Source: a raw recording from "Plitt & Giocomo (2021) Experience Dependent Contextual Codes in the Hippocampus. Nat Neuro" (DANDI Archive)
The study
Head-fixed mice run virtual linear tracks whose appearance blends between two extremes (morph 0 and 1) during two-photon imaging of hippocampal CA1 through a cannula. The authors ask how prior experience shapes the way CA1 represents position and context.

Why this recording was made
It is one of many sessions, not chosen for its content. Awake male mouse R5 (CaMKII-cre) is in the rare morph group, trained largely on the extremes. GCaMP6f in excitatory neurons of the pyramidal layer brightens as calcium rises with firing. Left: fluorescence. Right: same field, rise above each pixel's clip median divided by local noise; active cells are bright spots, fine speckle is noise, and decreases are not shown. 140 frames, 0 to 44.95 s, about 0.32 s apart; each averages 5 raw frames, with 2x2 binning, rigid alignment and smoothing over neighbouring frames, so fast timing is blurred. No scale; orientation may be rotated or mirrored. Laps, all nominal morph 0: 2.8-14.7, 18.1-30.3 and 35.3 s to past the end. Rewards: 7.3 s (241 cm), 24.1 s and 41.3 s (both 323 cm). Licking: 7.2-8.5, 24.1-26.1, 41.2-42.3 s. Running is slowest, 12-13 cm/s, at 24-26 and 40-42 s.

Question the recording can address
Which cells are active, when, and does activity relate to track position, reward, running or the gaps between laps?

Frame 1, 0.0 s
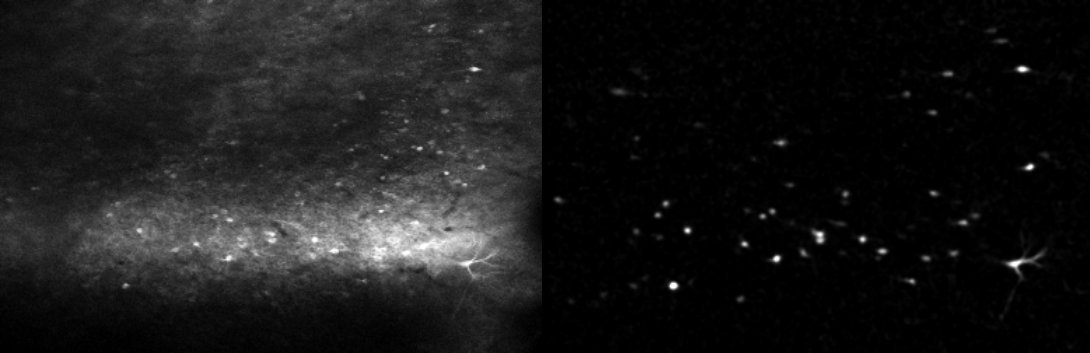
CA1 pyramidal neurons sit in a thin, crowded cell layer, which this plane catches as a bright band of GCaMP6f-expressing tissue, with scattered labelled cells on one flank and darker tissue on the other. They receive input mainly from CA3 and entorhinal cortex, while local inhibition keeps firing sparse. In other work, many act as place cells, each firing in a restricted part of a track, and a change of context can reshuffle which cells fire and where. The study asks how experience shapes that code. Because all three laps here are nominally the same morph, this clip can test repetition across laps and links to reward or gaps, but not context discrimination.

The mouse is now between laps, yet still running, so this is not quiet rest. A few dozen scattered cells stand above their own median calcium while most of the layer does not, already a sparse ensemble. Neighbouring somata differ sharply, and two touching cells are elevated together. One neuron at the end of the band shows raised calcium in its soma and branching dendrites, probably after strong or burst firing. Some of these signals may be slow GCaMP decay from earlier spikes, and one frame cannot reveal any cell's tuning.

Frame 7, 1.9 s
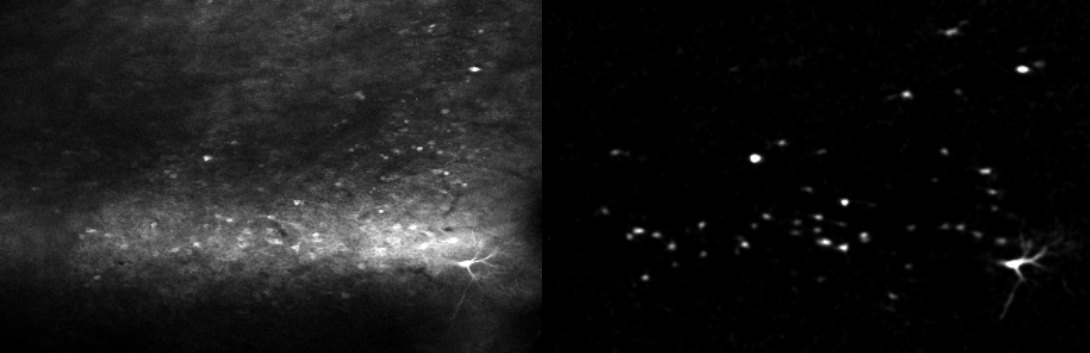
The active CA1 ensemble turns over within two seconds while the mouse is still between laps, so the hippocampus is not holding one fixed pattern through the gap. Several initially elevated cells, including the touching pair, fade over about a second, consistent with firing stopping and calcium being cleared. Others rise in staggered order: above the band, one cell peaks around 0.6-1.0 s and fades, while its neighbour climbs until about 1.3 s and stays high. Another cell, far above the band, brightens until about 1.0 s and then declines only slowly, so it can stay visible without firing throughout.

The branching neuron dims until about 1.0 s, then brightens again in soma and dendrites. This fits renewed spiking, probably with action potentials backpropagating into the dendrites, though slight axial brain movement could contribute. The staggered timing across other cells argues against movement alone. These changes precede the first lap, so they cannot yet be assigned to track position; running or internally generated sequences are possible drivers.

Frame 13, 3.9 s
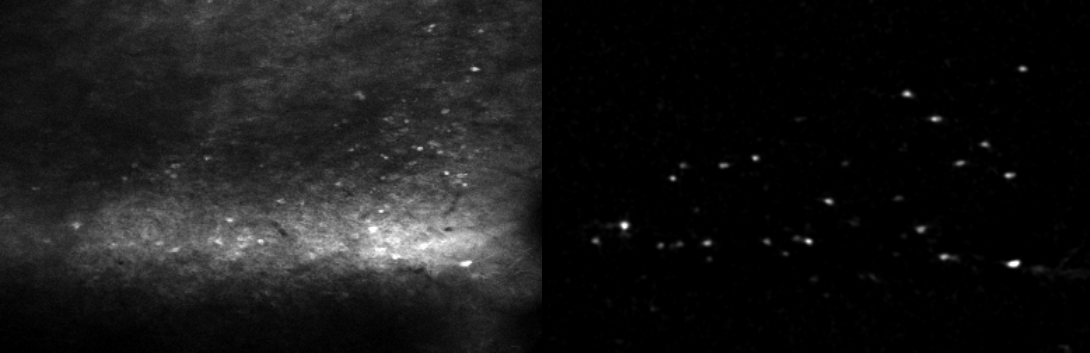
CA1 replaces most of its active ensemble as the mouse enters the first lap at 2.8 s. Many band cells raised in the gap fade from about 2.3 s, leaving a trough near 2.9 s. Their decline starts before lap onset, so the new scene probably did not cause all of it, though temporal smoothing blurs that order.

A different set then rises in sequence: a cell above the band peaks around 3.2-3.6 s and is already falling by 3.9 s, as several neighbours and a cell at the band's far end climb. This fits place cells near the track start, but a response to scene onset is equally possible; the starts at 18.1 and 35.3 s will test repetition.

Turnover is incomplete: a few gap-active cells above the band persist into the lap, some dimming. The branching neuron loses most dendritic signal while its soma stays bright, perhaps because thin dendrites clear calcium faster, although an axial shift could contribute.

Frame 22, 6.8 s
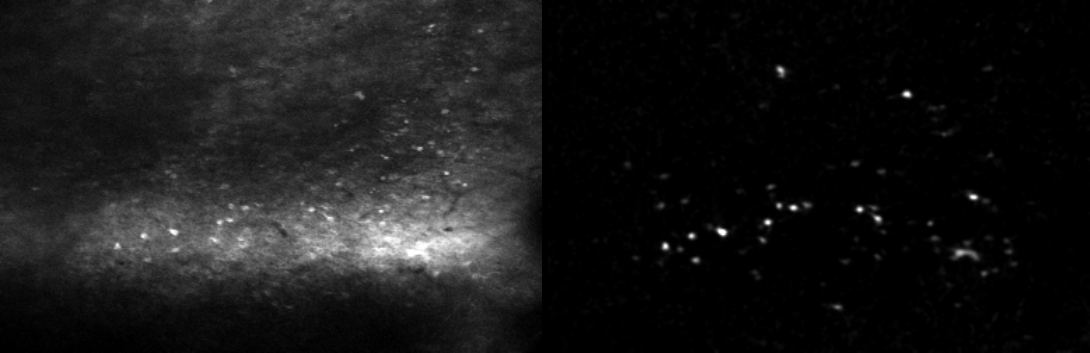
CA1 passes activity through successive sets of pyramidal neurons as the mouse runs toward the 7.3 s reward, as expected if cells fire in different stretches of track. Most cells above the band that were active near lap start fade by about 5.2 s, with one peaking late, at 4.5-4.9 s. A group in the band is strong around 4.5-4.9 s and dims by 5.8 s. Others replace it: one neuron is bright at 5.8 s, followed by its neighbour by 6.5 s. The branching neuron's soma fades gradually, so its activity did not last through the lap.

By 6.8 s a new group has brightened along the other half of the band, before reward and licking. A response to reward itself is therefore unlikely, but position and anticipation remain possible; because later rewards come at 323 cm, those laps can help separate them. One cell far above the band dims, then brightens again, perhaps a second firing field. Sequential firing from elapsed time or distance run could look the same within one lap.

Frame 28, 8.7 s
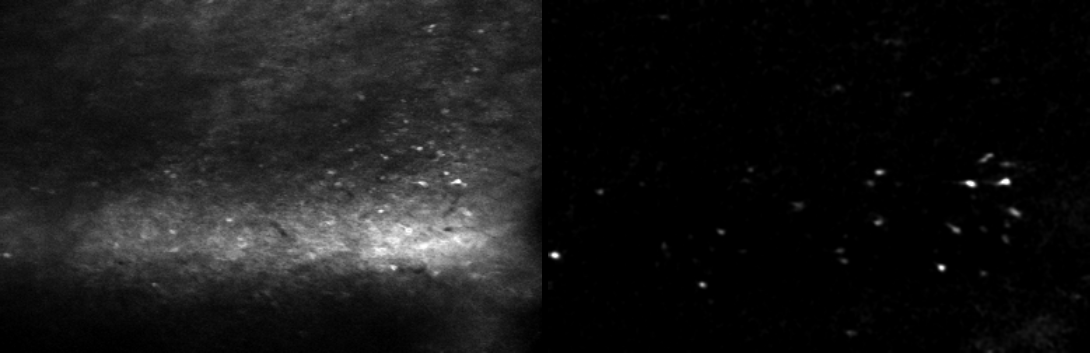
CA1 hands activity to a smaller, different ensemble as the mouse takes reward and licks. The group along one half of the band, bright at 6.8 s, fades progressively and is mostly dim by 8.4 s, so it did not keep firing through reward consumption; its slow decline probably includes GCaMP decay.

Other neurons rise around reward. One above the band appears by 7.1 s, peaks at 7.4-7.8 s and then fades, while one at the band's far end becomes visible at 7.4 s and stays bright. The smoothing blurs whether the first rise precedes reward, so anticipation, reward, licking and position all remain possible. A second wave comes later: two neighbouring cells above the band climb from about 8.1-8.4 s and are strongest at 8.7 s, as licking ends, which fits fields just past this location better than an immediate reward response. If reward drives the 7.4 s cells, they should return at 24.1 and 41.3 s, despite the different position.

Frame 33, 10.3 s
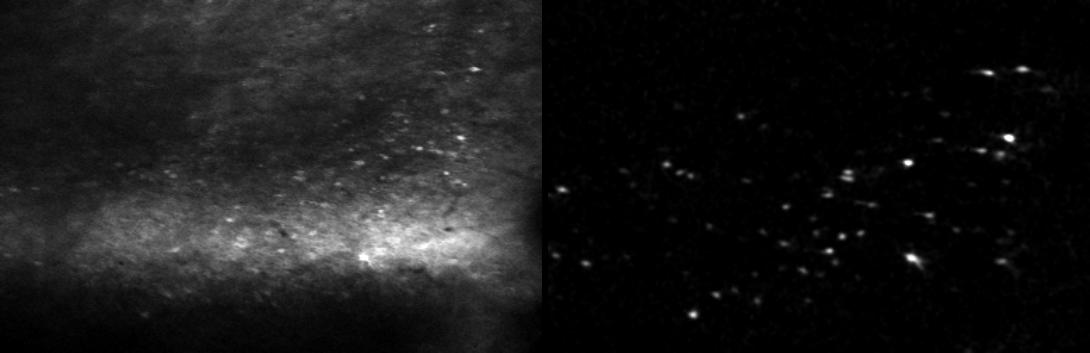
CA1 recruits a broader set of pyramidal neurons as the mouse runs on past the reward, so the sequence continues with no reward, licking or lap boundary to drive it. That strengthens the case for position, although distance run or elapsed time since reward could order the cells the same way.

The handover is staggered. The two neighbours that rose at the end of licking stay strong until about 9.4 s and are nearly gone by 10.0 s. Another cell above the band peaks at 9.4 s and fades as two others climb from 9.7 s and stay high. At the band's edge, one neuron falls silent before a nearby one brightens, soma and short process together, so close neighbours again differ in timing. By 10.3 s two cells far above the band have joined.

The far-end cell active since 7.4 s holds until about 9.4 s, then dims. It outlasts licking by about a second, which fits a broad place field or slow GCaMP decay after reward-related firing.

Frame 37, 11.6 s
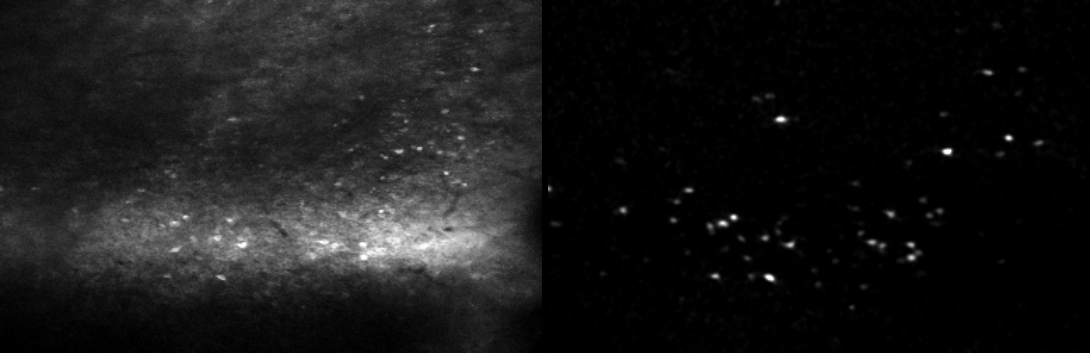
CA1 replaces much of its ensemble again while the mouse runs through the later part of the lap, with no reward, licking or lap boundary to trigger the change. Activity shifts toward neurons in the band: a close pair above it fades by 11.0-11.3 s, as does a bright neighbour slightly later, while new band cells come up one after another.

One mid-band neuron, barely visible at 10.3 s, brightens in its soma and short branches by 10.7 s, peaks around 11.0-11.3 s and is weaker by 11.6 s. This is a brief bout, probably a burst invading the proximal dendrites. A nearby cell at the band's lower edge becomes prominent only at 11.3 s and is brightest at 11.6 s, as two neighbours elsewhere in the band strengthen together. Meanwhile, a neuron well above the band appears at 11.3 s and is strong by 11.6 s.

Such staggered onsets, with another upper cell staying bright until 11.3 s, argue against axial movement alone. They fit successive place fields, but only later laps can show repetition.

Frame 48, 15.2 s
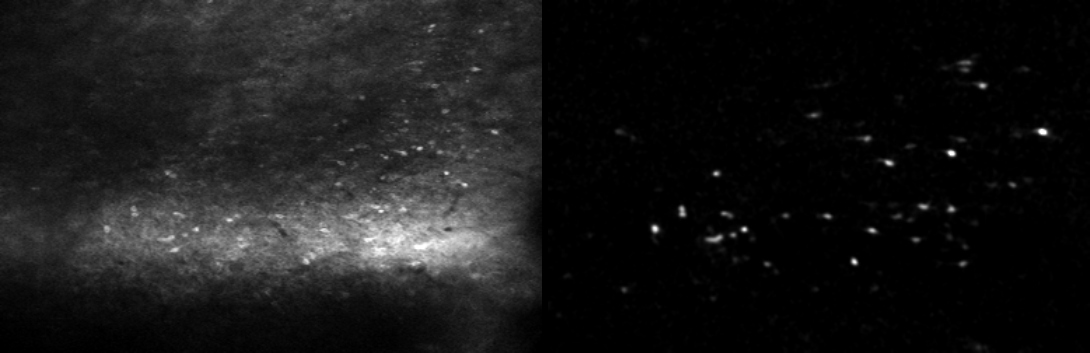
CA1 carries its sequence to the end of the lap and then enlists a broader ensemble as the mouse leaves the track, while still running. The lower-edge neuron bright at 11.6 s is nearly gone by 12.3 s. Well above the band, one neuron fades as its neighbour comes up, stays strong from 12.9 to 13.9 s and is gone by 15.2 s; a band cell has a shorter bout, peaking near 13.6 s. Such staggered, limited bouts fit late-track place fields. The curved signals at 12.3-12.9 s include one bordering the dark vessel-like profile, so slight tissue movement probably contributes there.

Active cells are fewer at 13.6-13.9 s. Several others have risen by 14.6 s, just before the lap ends at 14.7 s, and two still remain at 15.2 s. More cells at one end of the band and above it join by then. The gap therefore is not silent, but the change is not a clean reset at the boundary; end-of-track position, anticipation or scene change could contribute. The 30.3 s lap end can test this.

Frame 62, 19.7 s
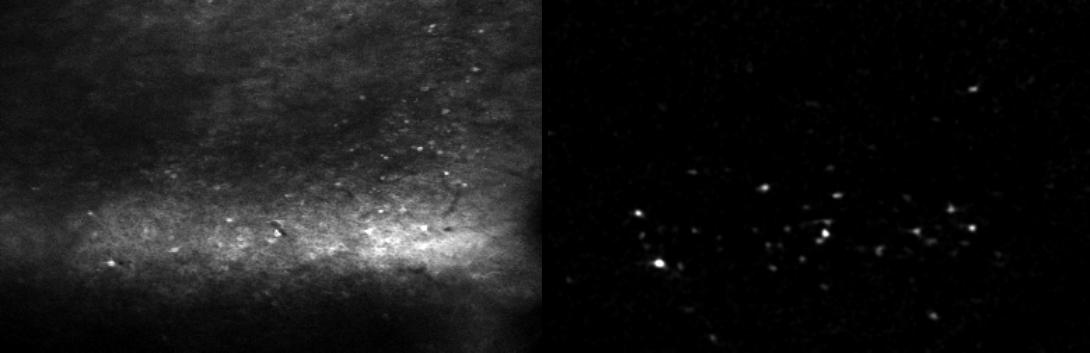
CA1 keeps cycling through small ensembles during the gap, then shifts toward neurons in the band as the second lap begins. A neuron far above the band brightens with its fine processes by 15.8 s and fades gradually to 18.1 s; it is the same neuron that was raised in the first gap and briefly late in the first lap, so gaps recruit at least one cell twice. Two neighbours at the band's lower edge are strong together by 16.8 s, but one is nearly gone at 17.5 s while the other lasts to 18.1 s, so they do not share one firing bout.

As in the first gap, much of the activity above the band declines before lap onset, which weakens the idea that the new scene shuts it off. A mid-band neuron is already rising at 17.5 s and peaks at 18.1 s in soma and radiating processes, probably a burst invading its dendrites. It then wanes as an adjacent cell brightens by 19.7 s. Within the lap, a cell just above the band is strong at 19.1 s, and two at one end are bright by 19.7 s. Early-track place fields or scene-onset responses are both possible, but nearly all the cells that marked the first lap's start stay dim here, so neither is a fixed response to starting a lap.

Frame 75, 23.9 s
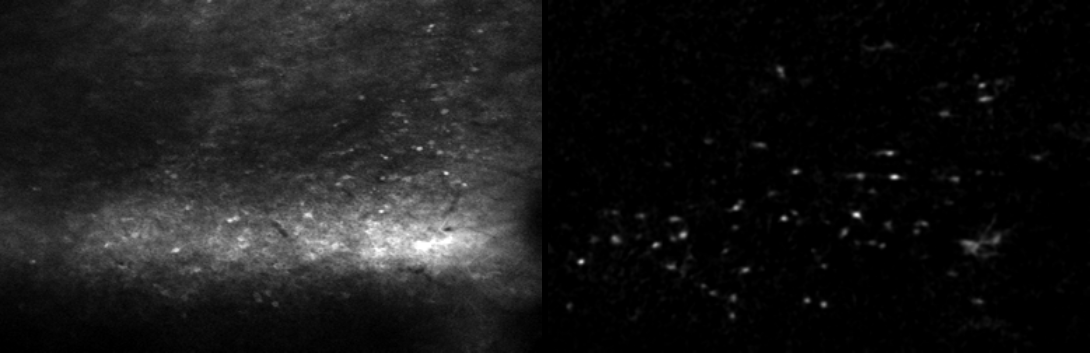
CA1 keeps handing activity from cell to cell as the mouse runs toward the second reward, then shifts to a broader, weaker ensemble just before it arrives. At the band's lower edge, the cell bright at 19.7 s wanes by about 21.3 s while its neighbour, clearly active from 20.4 s, outlasts it and is weak by 22.6 s. Farther along this edge, another close pair has a shorter bout and is weak by 22.0 s, one of them firing again near 23 s. A band cell active at 21.3-22.3 s, near 210 cm, also fired around 240 cm on the first lap at the time of reward; its return without reward favours position. A cell below the band then peaks at 22.6-23.3 s, alongside one far above it, and a dimmer neighbour touching the first may be active too. Such offset bouts fit neighbouring place cells with overlapping fields.

By 23.9 s those strong signals have dimmed and many cells are modestly raised. At the band's end, a diffuse body with dendrite-like processes brightens from about 23.3 s. It lies clear of the branching neuron of the first gap, whose soma stays at baseline, so another cell or cells must be responsible. This precedes reward and licking at 24.1 s, so position, anticipation or slowing are likelier drivers than reward itself. Slight tissue movement as the mouse slows probably adds to the diffuse signals.

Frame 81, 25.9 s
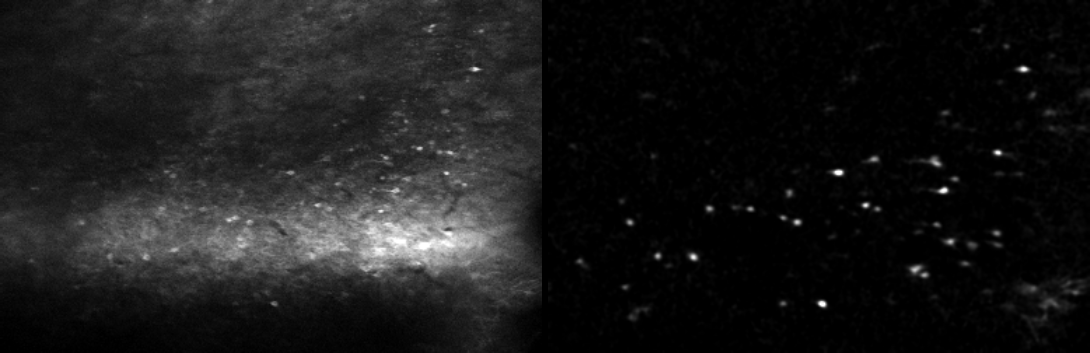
CA1 keeps turning over its ensemble while the mouse takes reward and licks at its slowest running speed, so reward consumption does not hold one fixed pattern. A neuron above the band, faint at 23.9 s, jumps by 24.3 s, peaks near 24.6 s and is weak by 25.9 s; smoothing prevents a firm order relative to the 24.1 s reward. A string of lower-edge cells has a similar but shorter bout. One of them also fired about half a second after the first reward, at a position some 80 cm earlier, which makes it a candidate for a response to reward or licking. A neuron higher above the band behaves in the opposite way: it fires here near 323 cm and did so at 327 cm on the first lap, where no reward came, so position explains it better.

Later the neuron far above the band that fires in the gaps climbs from 24.9 s and stays bright, then several more rise above and within the band by 25.5-25.9 s. With little distance covered, elapsed time, licking or reward could drive this as well as position.

The dendrite-like signal at the band's end resolves into at least two adjacent bodies. From 25.5 s, a mesh of processes brightens below the band's end, perhaps dendritic calcium, though axial movement is also plausible.

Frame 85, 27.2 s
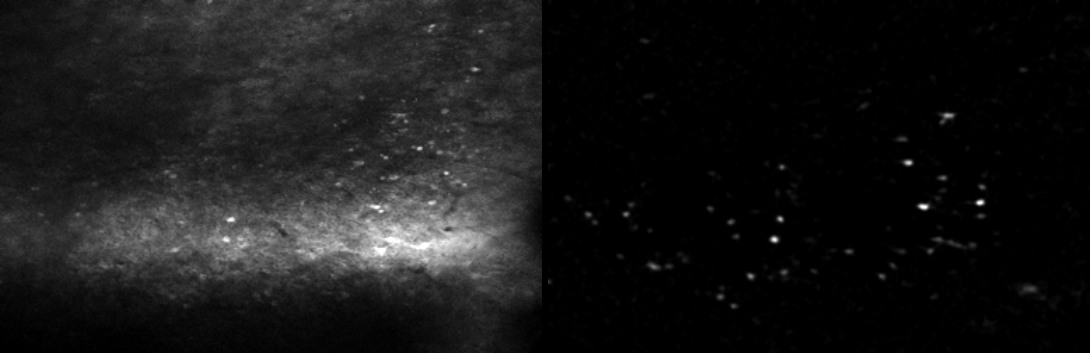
CA1 drops most of its late-reward ensemble and builds a new one as licking ends at 26.1 s and the mouse runs on past the reward. A neuron far above the band, several others nearer it and a close pair in the band all fade over about a second, consistent with firing stopping and GCaMP signal decaying.

Their replacements start at different times. One band cell is strong by 26.2 s and nearly gone by 27.2 s, a lower-edge cell peaks near 26.5 s, and another band cell climbs from 26.5 s. Two neurons near the band's upper edge then appear by 26.8 s and are brightest at 27.2 s. This fits fields just beyond the reward, but the end of licking or faster running could also drive it.

The mesh below the band's end disappears by about 26.8 s while an adjacent diffuse body persists, so a uniform axial shift alone is less likely. An elongated process within the band becomes clearer, perhaps a dendrite with raised calcium.

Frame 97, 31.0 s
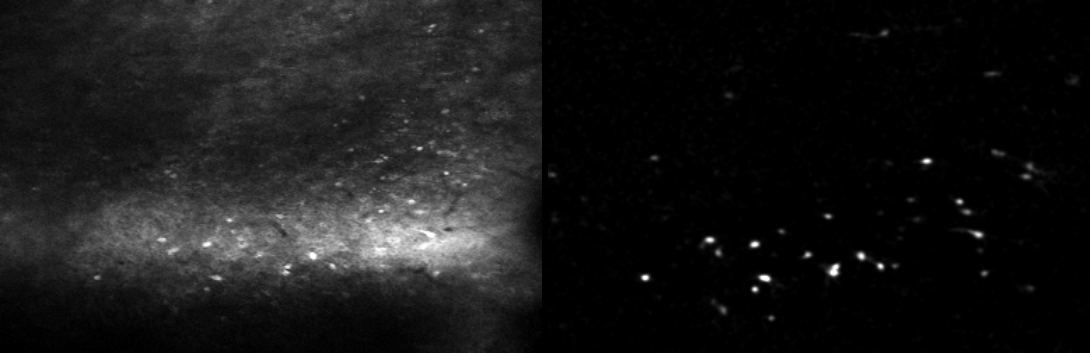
CA1 carries its sequence through the end of the second lap and then brings up a strong new ensemble along the band's lower edge as the track ends at 30.3 s. Around 27.8 s many neurons are only modestly raised. Activity then concentrates into fewer, stronger bouts: two close neighbours just above the band are bright together at 29.1-29.8 s and faint by 30.4 s, so they share timing that other neighbours here do not. Such bouts fit overlapping late-track place fields.

The handover straddles the boundary. One lower-edge neuron is bright at 29.8 s and fading by 30.4 s as adjacent cells rise, one with a visible process; more have joined by 31.0 s, when a mid-band cell bright at 30.4 s has weakened. As after the first lap, the gap opens with an active ensemble rather than silence. Some of its members repeat: that mid-band cell also fired as the first lap ended (14.6-15.2 s), and another band cell, bright at 31.0 s, fired about a second after that lap's end. Most of the strong lower-edge cells did not fire then, so the lap-end ensemble overlaps rather than recurs. Scene change, end-of-track position or elapsed running could each drive the repeats, and smoothing blurs the order at the boundary.

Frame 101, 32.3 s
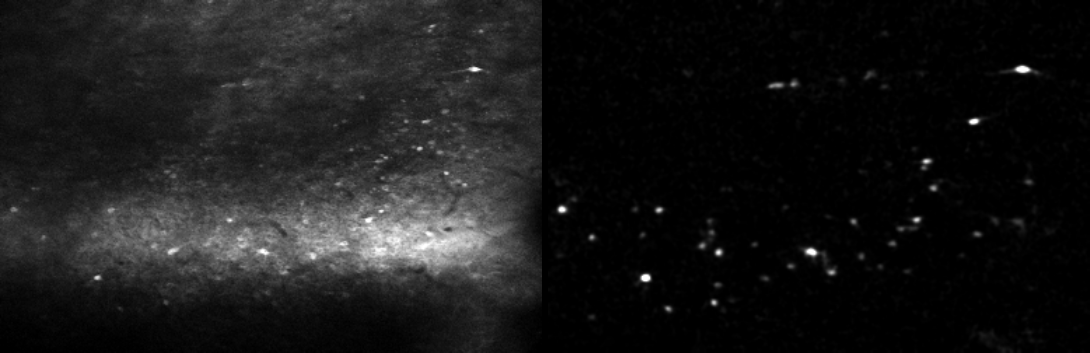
CA1 retires most of the lap-end ensemble over about a second and brings up another during the gap, so leaving the track starts changing activity rather than one held state. Most lower-edge cells fade gradually from about 31.4 s, consistent with firing stopping and GCaMP decaying. One at that edge stays bright throughout and brightens again near 32 s, implying renewed firing; it also had a bout in the first gap. A mid-band neuron strengthens steadily, soma and nearby process together, and is dominant by 32.3 s.

Far above the band, one neuron jumps between 31.4 and 31.7 s, with dendrites extending from opposite sides of its soma, then stays bright; a strong burst invading the dendrites is likely. Another neuron follows nearby at 32.0 s. The first is the same neuron that was raised in the first gap and rose about a second after the first lap ended, so it has now been active in every gap. It also fired near 320-330 cm on both laps, so the gap is not its only trigger; its firing is not simply tied to one place or to lap end.

Faint mesh below the band's end returns without reward or licking, weakening any specific link to them; slight axial movement remains possible.

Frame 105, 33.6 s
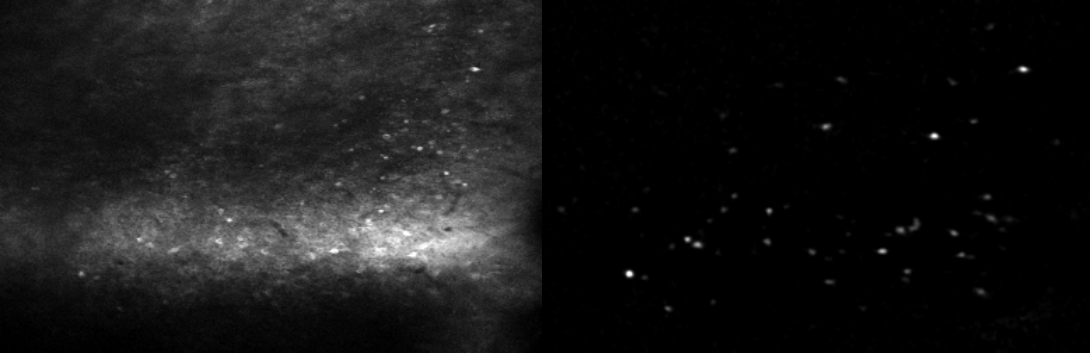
CA1 passes activity to a smaller ensemble midway through the gap, with no lap boundary, reward or licking to trigger it. The dominant mid-band neuron stays strong through 32.7 s and is faint by 33.6 s, while two cells above the band fade by about 33.0-33.3 s. Far above, the neuron with opposed dendrites loses its dendritic signal first while its soma dims more slowly, consistent with a past burst and faster calcium clearance from thin processes; its later-rising neighbour is nearly gone.

Replacements are staggered. At the lower edge, the persistently active cell finally fades as an immediate neighbour emerges at 33.0 s and becomes the brighter of the two. A band cell also appears by 33.0 s, and a neuron above the band climbs from barely visible at 33.3 s to strong at 33.6 s. Such separate onsets argue against axial movement alone. With the next scene still 1.7 s away, running, elapsed time or internal sequences are likelier drivers than track cues.

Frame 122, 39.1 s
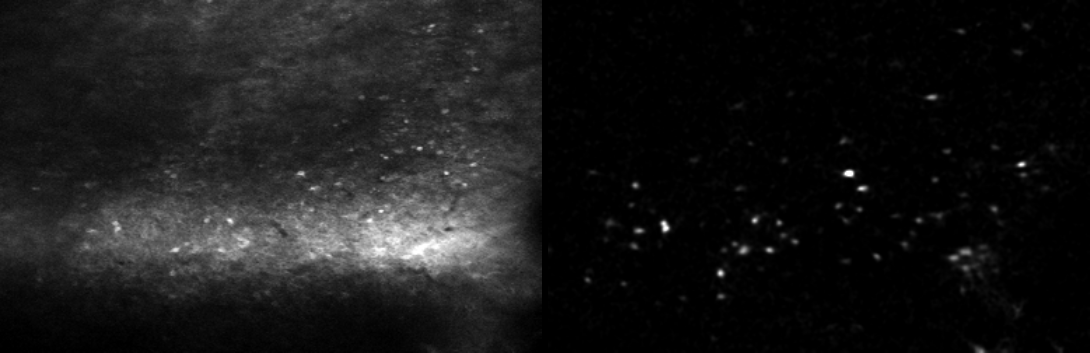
CA1 carries part of its gap ensemble across the third lap start at 35.3 s, then hands activity through new sets of cells as the mouse runs. A neuron at the band's upper edge is strong from 34.6 to 35.6 s, weaker at 36.2 s and gone by 37.2 s, so the new scene did not trigger its bout. Above the band, a cell active in the gap dims by 35.6 s, brightens again at 36.2 s and is nearly gone by 37.2 s, while its neighbour stays raised past 38 s. Near the upper edge, two close cells are active by 35.6 s; a third joins by 36.2 s and outlasts them. By 39.1 s another pair there is strong.

Some first-lap cells now return at matching stages. One band cell peaks within about 0.2 s of lap onset, as on lap one; a mid-band cell is dominant at 35.9 s, near 30 cm, where it fired on lap one; and one at the upper edge fires at 38.2 s, near 165 cm, against 185 cm before. All three were silent at these stages of lap two. This supports early-track fields, but time since lap start fits equally well, and the fields are not expressed on every lap.

Diffuse bodies and mesh return at the band's end by 39.1 s, about 2 s before reward, so reward cannot have triggered them; dendritic calcium or axial movement remains possible.

